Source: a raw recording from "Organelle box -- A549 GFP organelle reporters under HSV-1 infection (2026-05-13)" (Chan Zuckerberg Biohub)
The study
Live A549 human lung adenocarcinoma cells, each well carrying one GFP-tagged organelle marker, are left uninfected or given mCherry-tagged herpes simplex virus 1 (HSV-1) and imaged on a spinning-disk confocal.

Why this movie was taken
It is one of 16 infected fields (well C2, MOI 3) filmed with the MAP4 marker; 8 uninfected fields (well D2) are the control. The collection allows organelle reporters to be compared with and without virus; nobody chose this field for what it shows. Four panels show the same field: top left, GFP-MAP4 (microtubules), a maximum projection that may not span the cells' whole depth; top right, label-free phase, reconstructed from brightfield, one plane; bottom left, the virus's mCherry, which fills infected cells, one plane; bottom right, Hoechst (DNA), one plane. There are 8 frames, at 0, 3, 6, 9, 12, 15, 18 and 21 h after virus was added. Scale 0.352 µm per pixel. Fluorescence has fixed contrast and gamma 0.7, and the brightest parts can saturate. Bleaching, drift and focus are not corrected. Cells can move, divide or detach unseen between frames, and fields of one well may overlap.

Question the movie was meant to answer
Over 21 h after virus is added, do the microtubule marker, cell shape, viral mCherry and DNA stain change, and if so when and in which cells?

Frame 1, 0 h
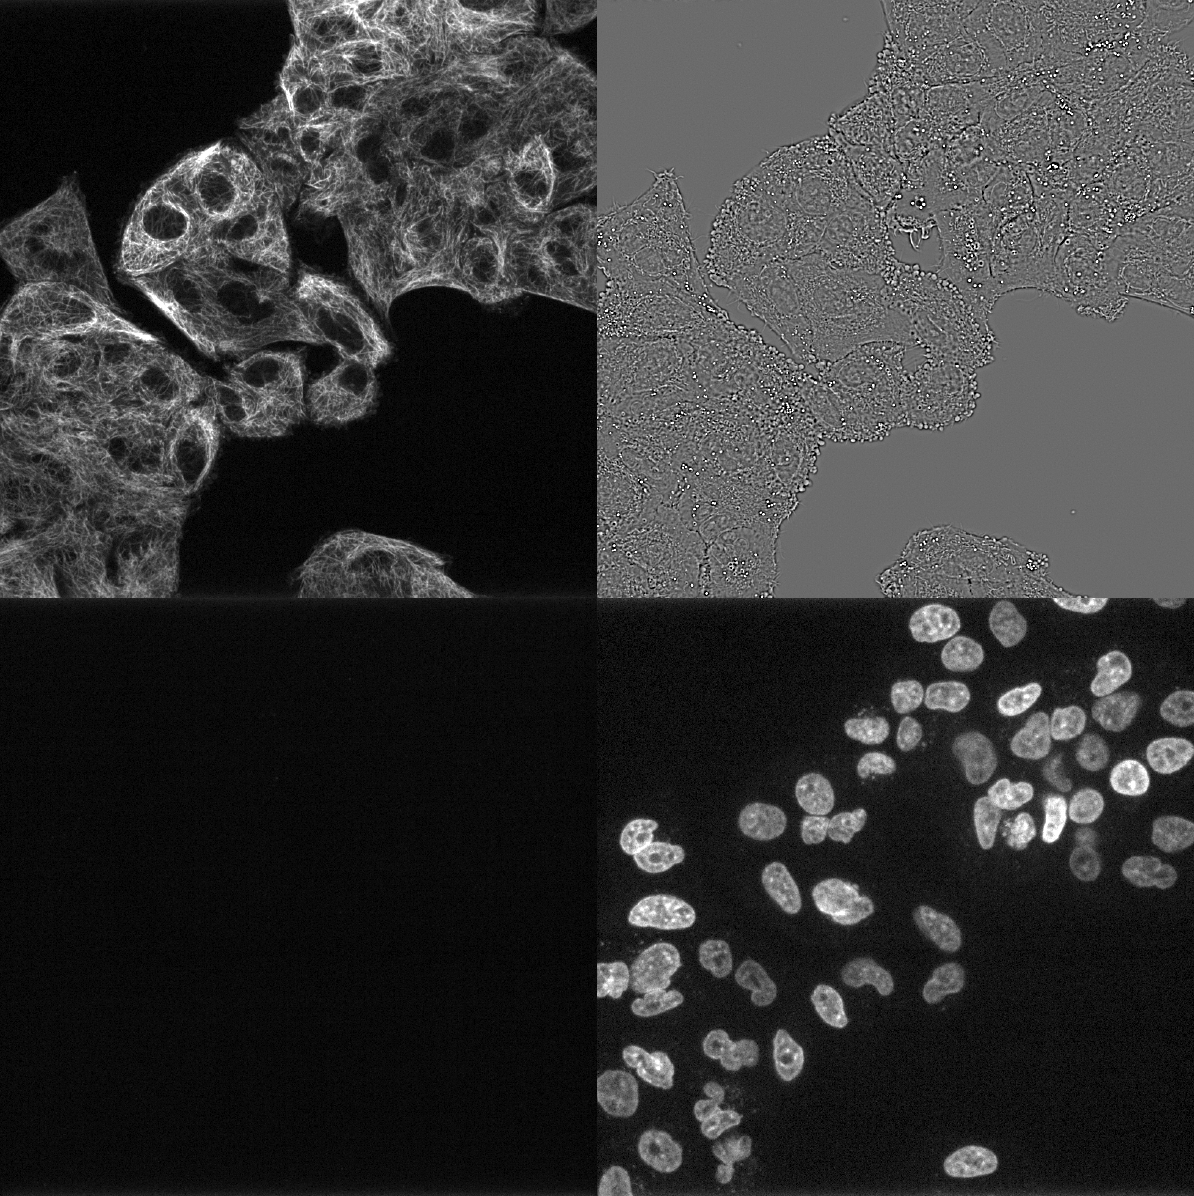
These A549 lung epithelial cells are still in their pre-expression state, spread flat in cohesive islands with open edges. GFP-MAP4, which binds along the microtubule lattice and helps stabilise it, shows fine filaments filling the cytoplasm, dense around many nuclei and bundled along some cell margins, while the nuclei themselves stay dark. Such networks normally support cell shape, organelle position and motor-driven transport.

HSV-1 is known to exploit them: incoming capsids ride dynein toward the nucleus and release their DNA through nuclear pores, and viral genes then switch on in a cascade. The nucleus becomes the replication site, so the experiment asks whether microtubules, cell shape and chromatin change as mCherry appears. At MOI 3, about 95% of cells would receive at least one infectious dose if virus spread evenly, but their timing could differ.

No cell yet shows mCherry above background, as expected, since the reporter must first be made. This cannot tell us which cells have bound virus. Hoechst shows mostly oval interphase nuclei with textured chromatin and dark, probably nucleolar, areas. Several are lobed or in clustered pieces, and MAP4 intensity varies between cells; this early, such differences probably predate infection and should not later be credited to the virus.

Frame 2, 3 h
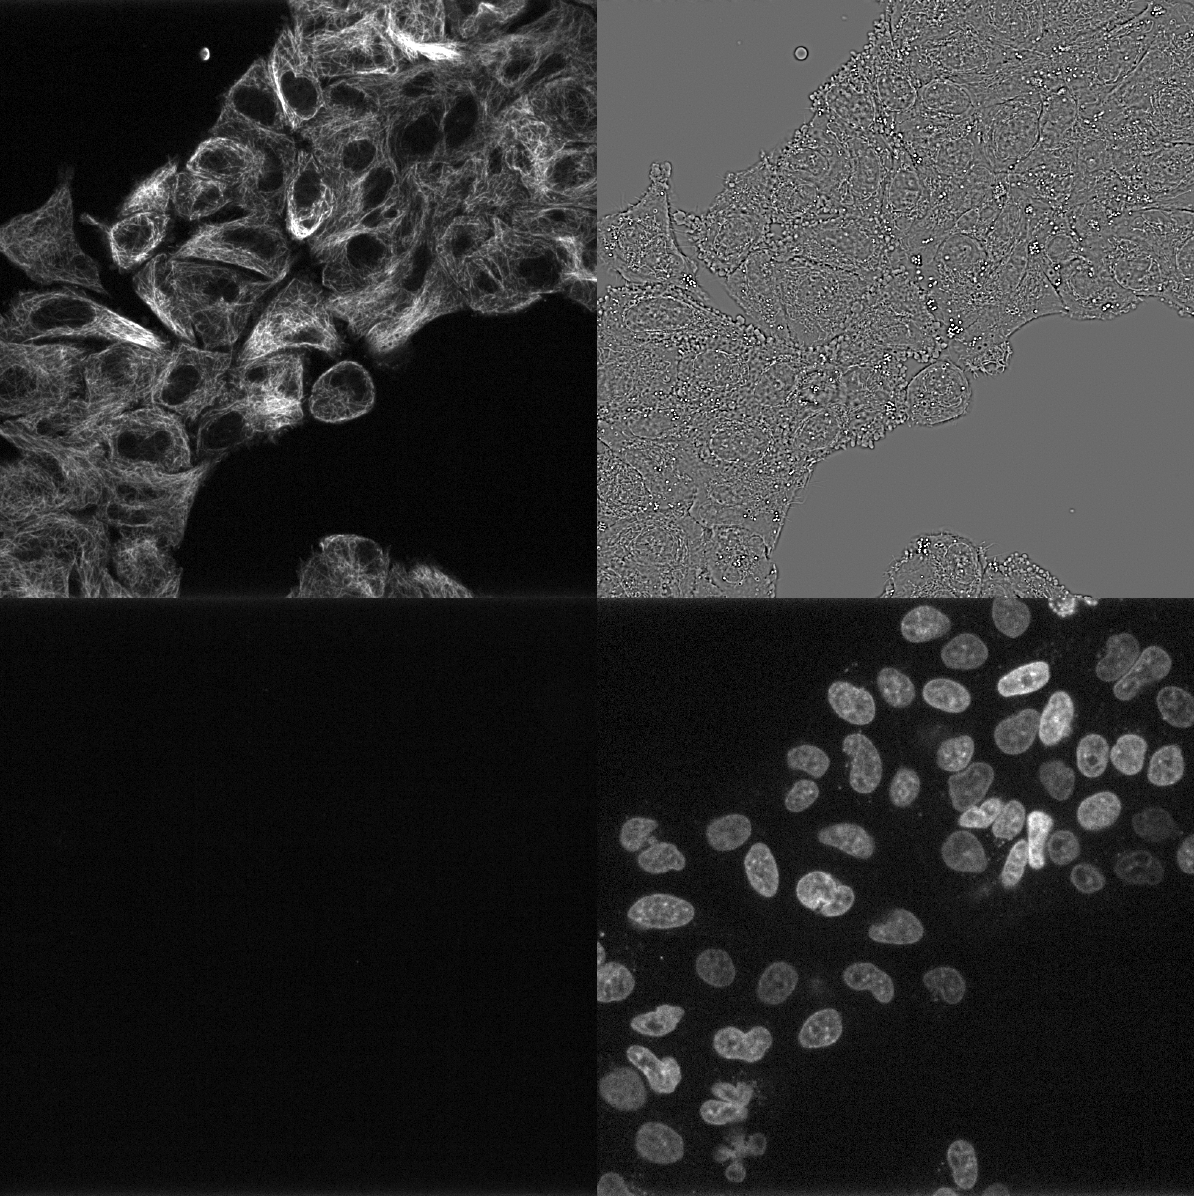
The cells are still behaving as a motile epithelium, with almost no visible sign of viral takeover. Neighbours have spread and shifted, sealing the small gap between the central group and the larger island and pushing parts of the free margin outward. The slit beside the triangular cell is narrower but still open. Such crawling normally depends on actin protrusion and adhesion turnover, with microtubules helping to polarise it; uninfected fields spread in the same way over these hours.

GFP-MAP4 still marks long filaments around dark nuclei. Its brighter bundles now lie in different places, including a strong tract in an elongated cell by the slit, as expected when cells change shape. One cell at the lower margin is compact, with MAP4 around its edge; that could be rounding or incomplete spreading.

mCherry is still at background in nearly all cells. One cell within the large island is about 30% above its neighbours, close to the detection limit, which is probably the first trace of reporter; entry and early transcription could be under way elsewhere. Many nuclei stain more dimly with Hoechst yet keep interphase texture. Uninfected nuclei also dim by 3 h, so bleaching or focus is likelier than viral chromatin remodelling. Lobed nuclei persist, supporting a pre-existing trait.

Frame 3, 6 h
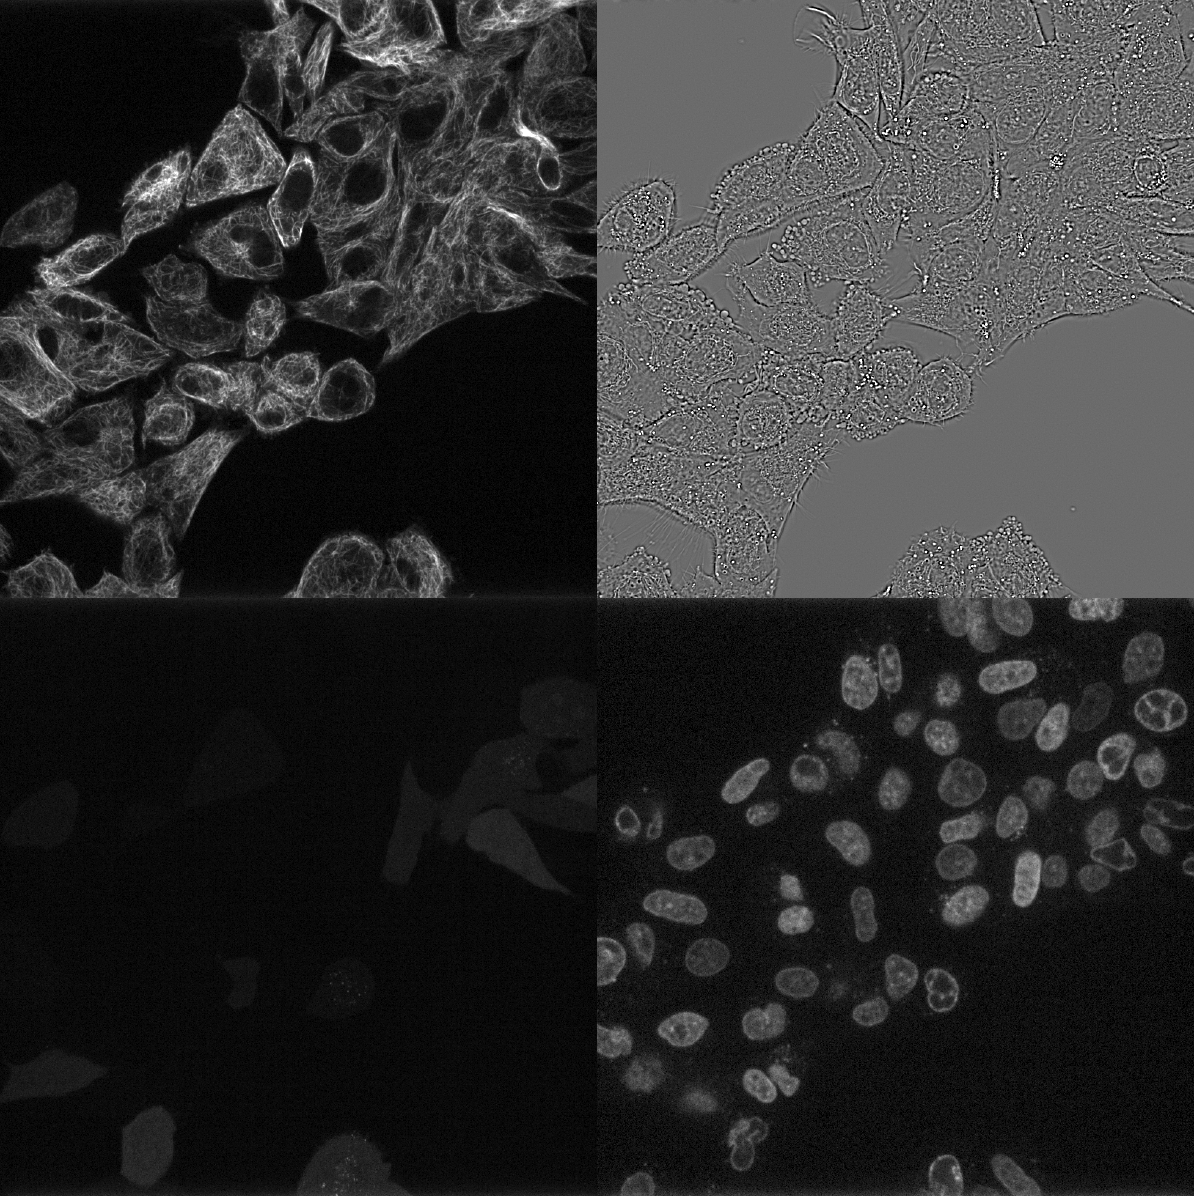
Infection has reached visible gene expression, and in several cells the virus has already reorganised the nucleus. A minority now contain faint mCherry, strongest in a group on the right of the large island, so expression is asynchronous; cells still dark may be infected but slower. Small mCherry puncta already dot the nuclear area of a few cells, including the compact lower-margin cell.

Many mCherry-positive cells, including that compact cell and the wedge-shaped cell on the right, have nuclei with dark interiors and Hoechst confined to the rim or thin strands. HSV-1 replication compartments are known to expand and push host chromatin outward (PMC6832731), the likely cause here. Not all match: an elongated mCherry-positive cell keeps ordinary chromatin texture.

The epithelium has also loosened. Gaps have opened across the central group, with thin retraction fibres left behind and several small, rounded cells. Some of these lack detectable mCherry, so early infection before reporter onset or an effect of infected neighbours remains possible. Ordinary motility is less likely, because uninfected fields kept spreading over the same hours. GFP-MAP4 filaments persist, though they curve tightly around nuclei in compact cells; this shows rearrangement with shape, not clear microtubule loss.

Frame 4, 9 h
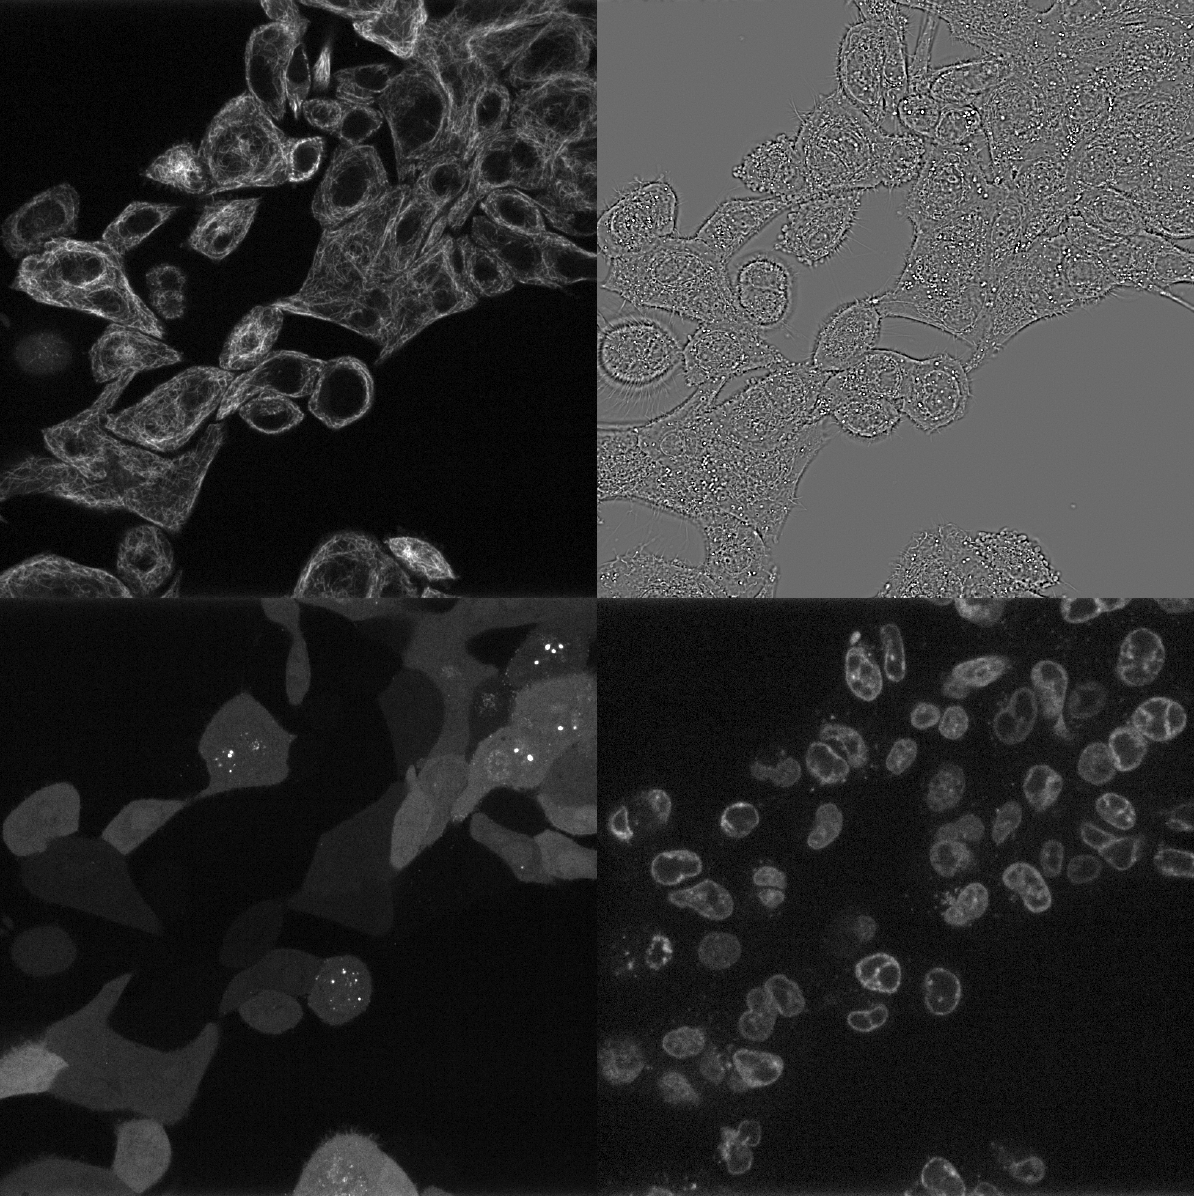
Infection has moved from a minority to most of the field. mCherry has brightened in the right of the island and appeared across the central and lower cells, as slower infections reach detectable expression. Hoechst is now pushed to rims and strands in many nuclei, probably including that of the elongated cell that kept ordinary texture at 6 h. This suggests that its replication compartments expanded after reporter onset. Bright mCherry puncta lie over or beside nuclei in several cells, and fine beads line the margins of one in the island; whether they are viral assemblies or reporter aggregates is unresolved.

Cohesion keeps failing: the central group has drawn apart, leaving a gap of about 40 µm between the left-hand cells and the large island, and holds on by narrow contacts. One mCherry-positive cell at the left has rounded up out of focus. Retraction does not simply track mCherry, since a dark cell has narrowed to a spindle while a bright one remains broad.

Microtubules persist but are redistributed. In the compact cell at the end of the central chain, MAP4 filaments that crossed the nucleus now form a peripheral ring, probably through rounding around a virus-altered nucleus. A dim, rounded, two-lobed body with barely detectable mCherry holds two interphase nuclei. Two small nuclei already lay apart there in adjoining cells at 6 h, so this is probably a rounded pair rather than a new division.

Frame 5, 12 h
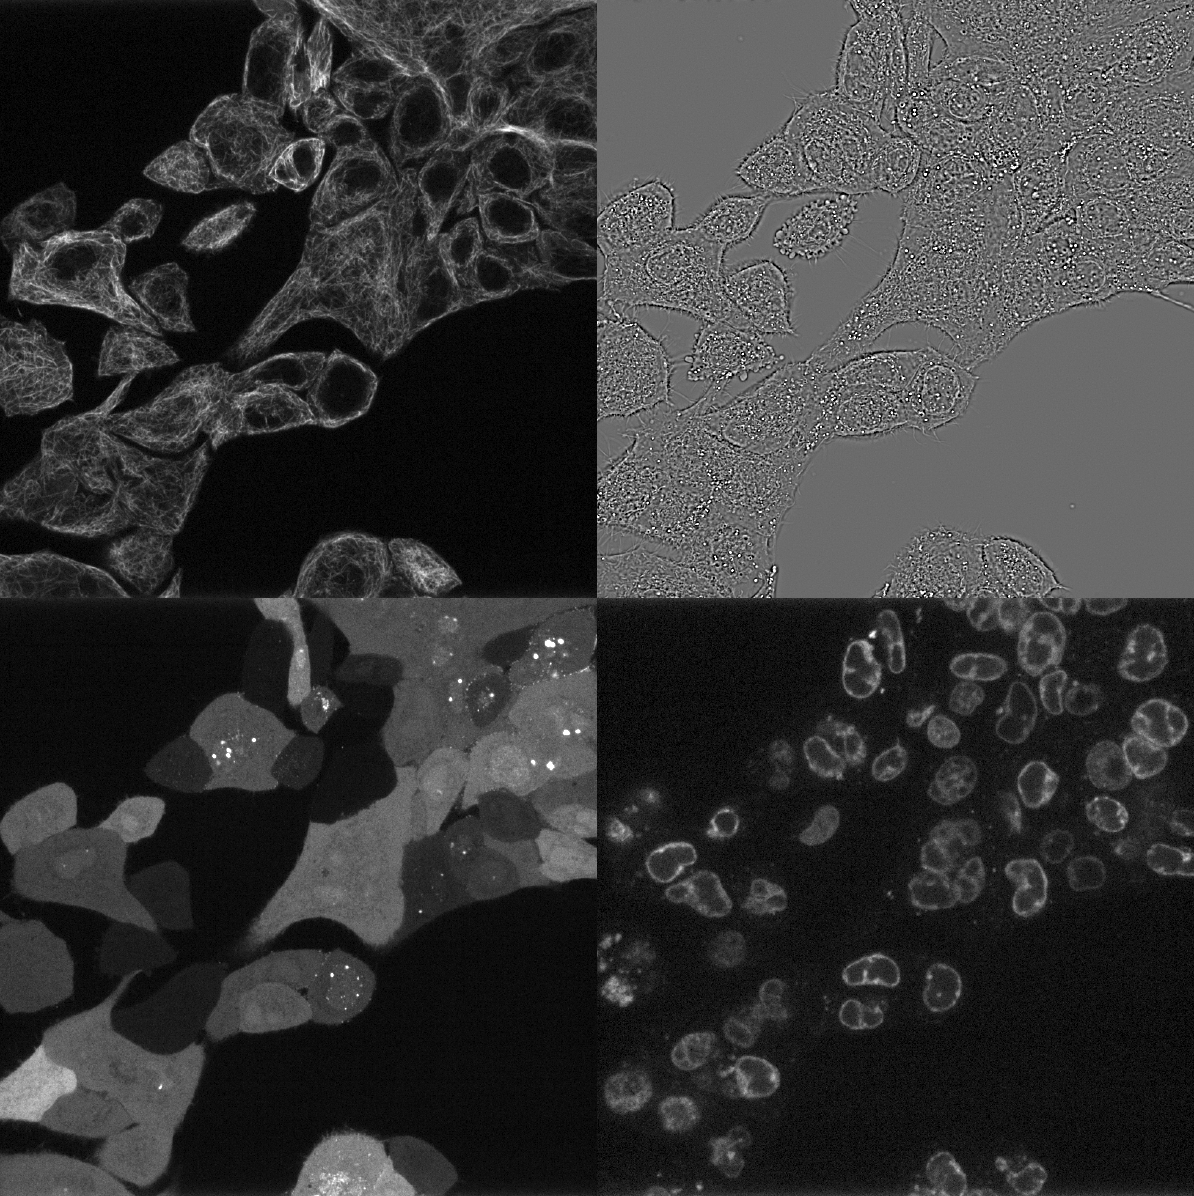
Viral expression now reaches almost every cell, and infected neighbours may be starting to fuse. mCherry has become detectable in the cells flanking the punctate upper cell and, faintly, at the island edge; the spindle cell stays at background. Signal also gathers over several nuclei, and puncta have grown or multiplied.

The large triangular cell on the island side of the gap is the best fusion candidate. Its mCherry rose about sixfold to match a formerly brighter, narrow neighbour, their boundary has partly vanished, and about six nuclear profiles lie clustered inside it. It now reaches down over the place of a compact cell no longer seen separately. HSV-1 glycoproteins can fuse cells, but overlap, migration and fresh expression could give the same picture. At the top of the island, even mCherry with no internal borders around crowded nuclei suggests another multinucleate area.

Rounding was reversible. The left-hand cell has spread again with filamentous MAP4, although its Hoechst lies in bright clumps beside a dim nucleus. The two-lobed body is now a spread cell with both nuclei clustered and no mCherry border between them, so its two cells may have merged. Microtubules remain extensive even in bright cells, while the marginated chromatin persists.

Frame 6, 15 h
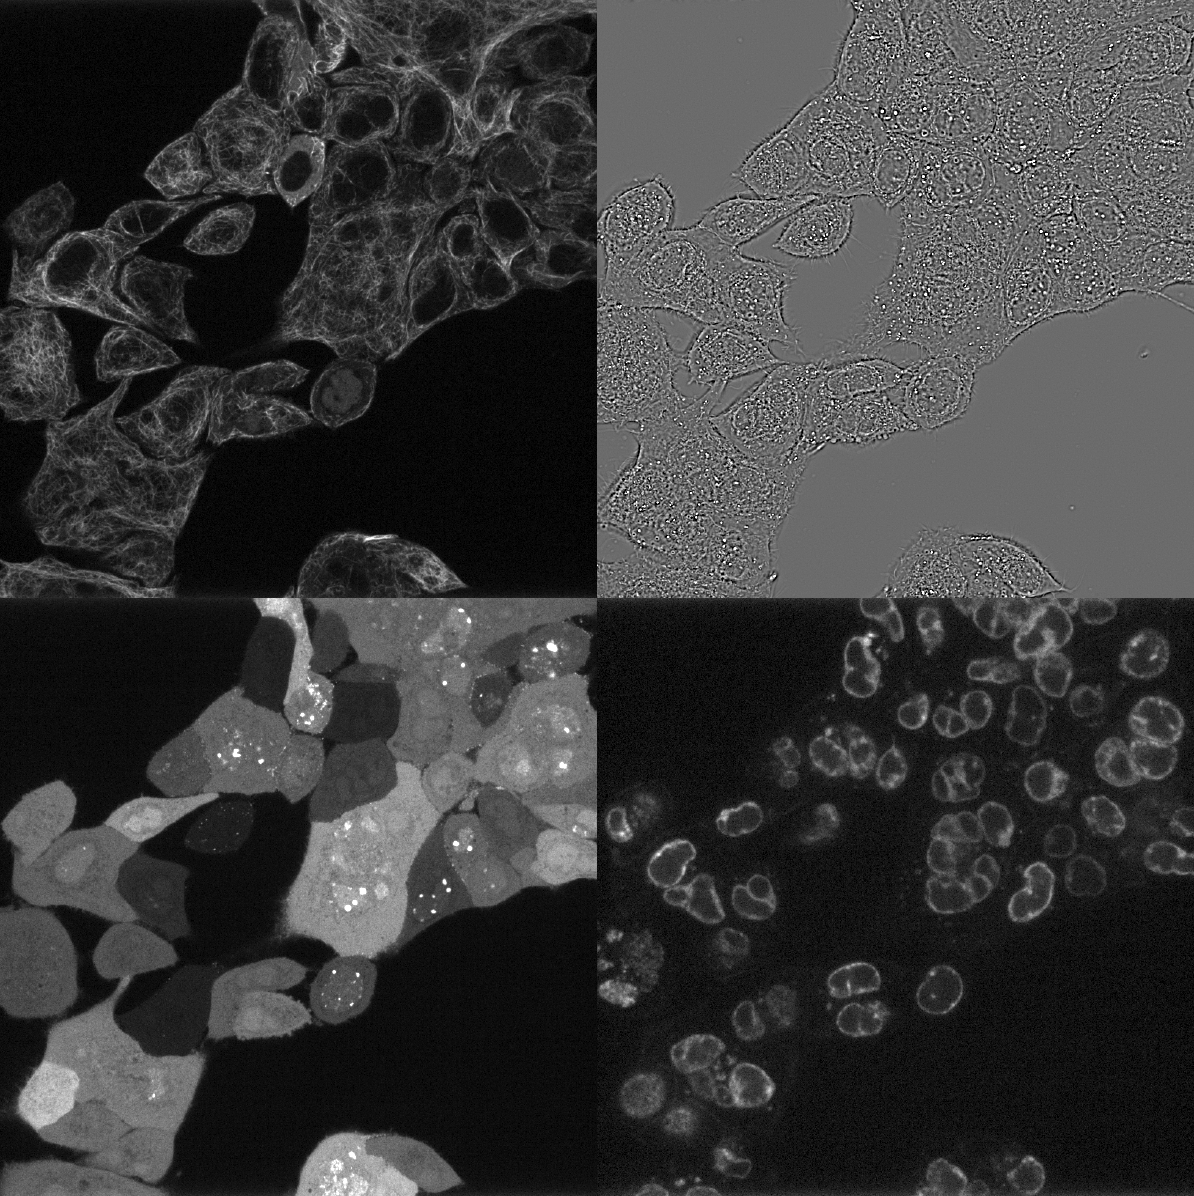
Late infection is now altering the microtubule system itself in a few cells. In the compact cell at the end of the central chain, the MAP4 ring has thinned and diffuse GFP with dark patches fills the nuclear area inside the Hoechst rim, which was dark at 12 h. MAP4 has probably left disassembling microtubules and entered the nucleus, perhaps through a weakened envelope, although signal projected from above could contribute. Its chain neighbours show fainter haze over their nuclei. Elsewhere the haze is cytoplasmic: a cell at the island edge and the narrow, very bright cell beside the punctate upper one have smooth MAP4 in place of many filaments, and in the edge cell the nucleus stays dark. That suggests microtubule loss without nuclear entry. In Vero cells the viral protein ICP0 disperses microtubules once it reaches the cytoplasm (PMC2882321); whether it acts here is unknown. Most other cells keep filaments.

The fusion candidate is stronger: the triangular cell has drawn in its tail, shares bright, continuous mCherry with its former narrow neighbour and surrounds a cluster of nuclei with large new puncta beside them. A nucleus that lay apart at 12 h has probably moved to the cluster. Its microtubules look more tangled, as expected without a single organising centre.

The spindle cell has broadened and gained faint mCherry with fine puncta, and the faint island-edge cell has brightened about fivefold and has hollowed chromatin. Every cell is now above background, a few only weakly.

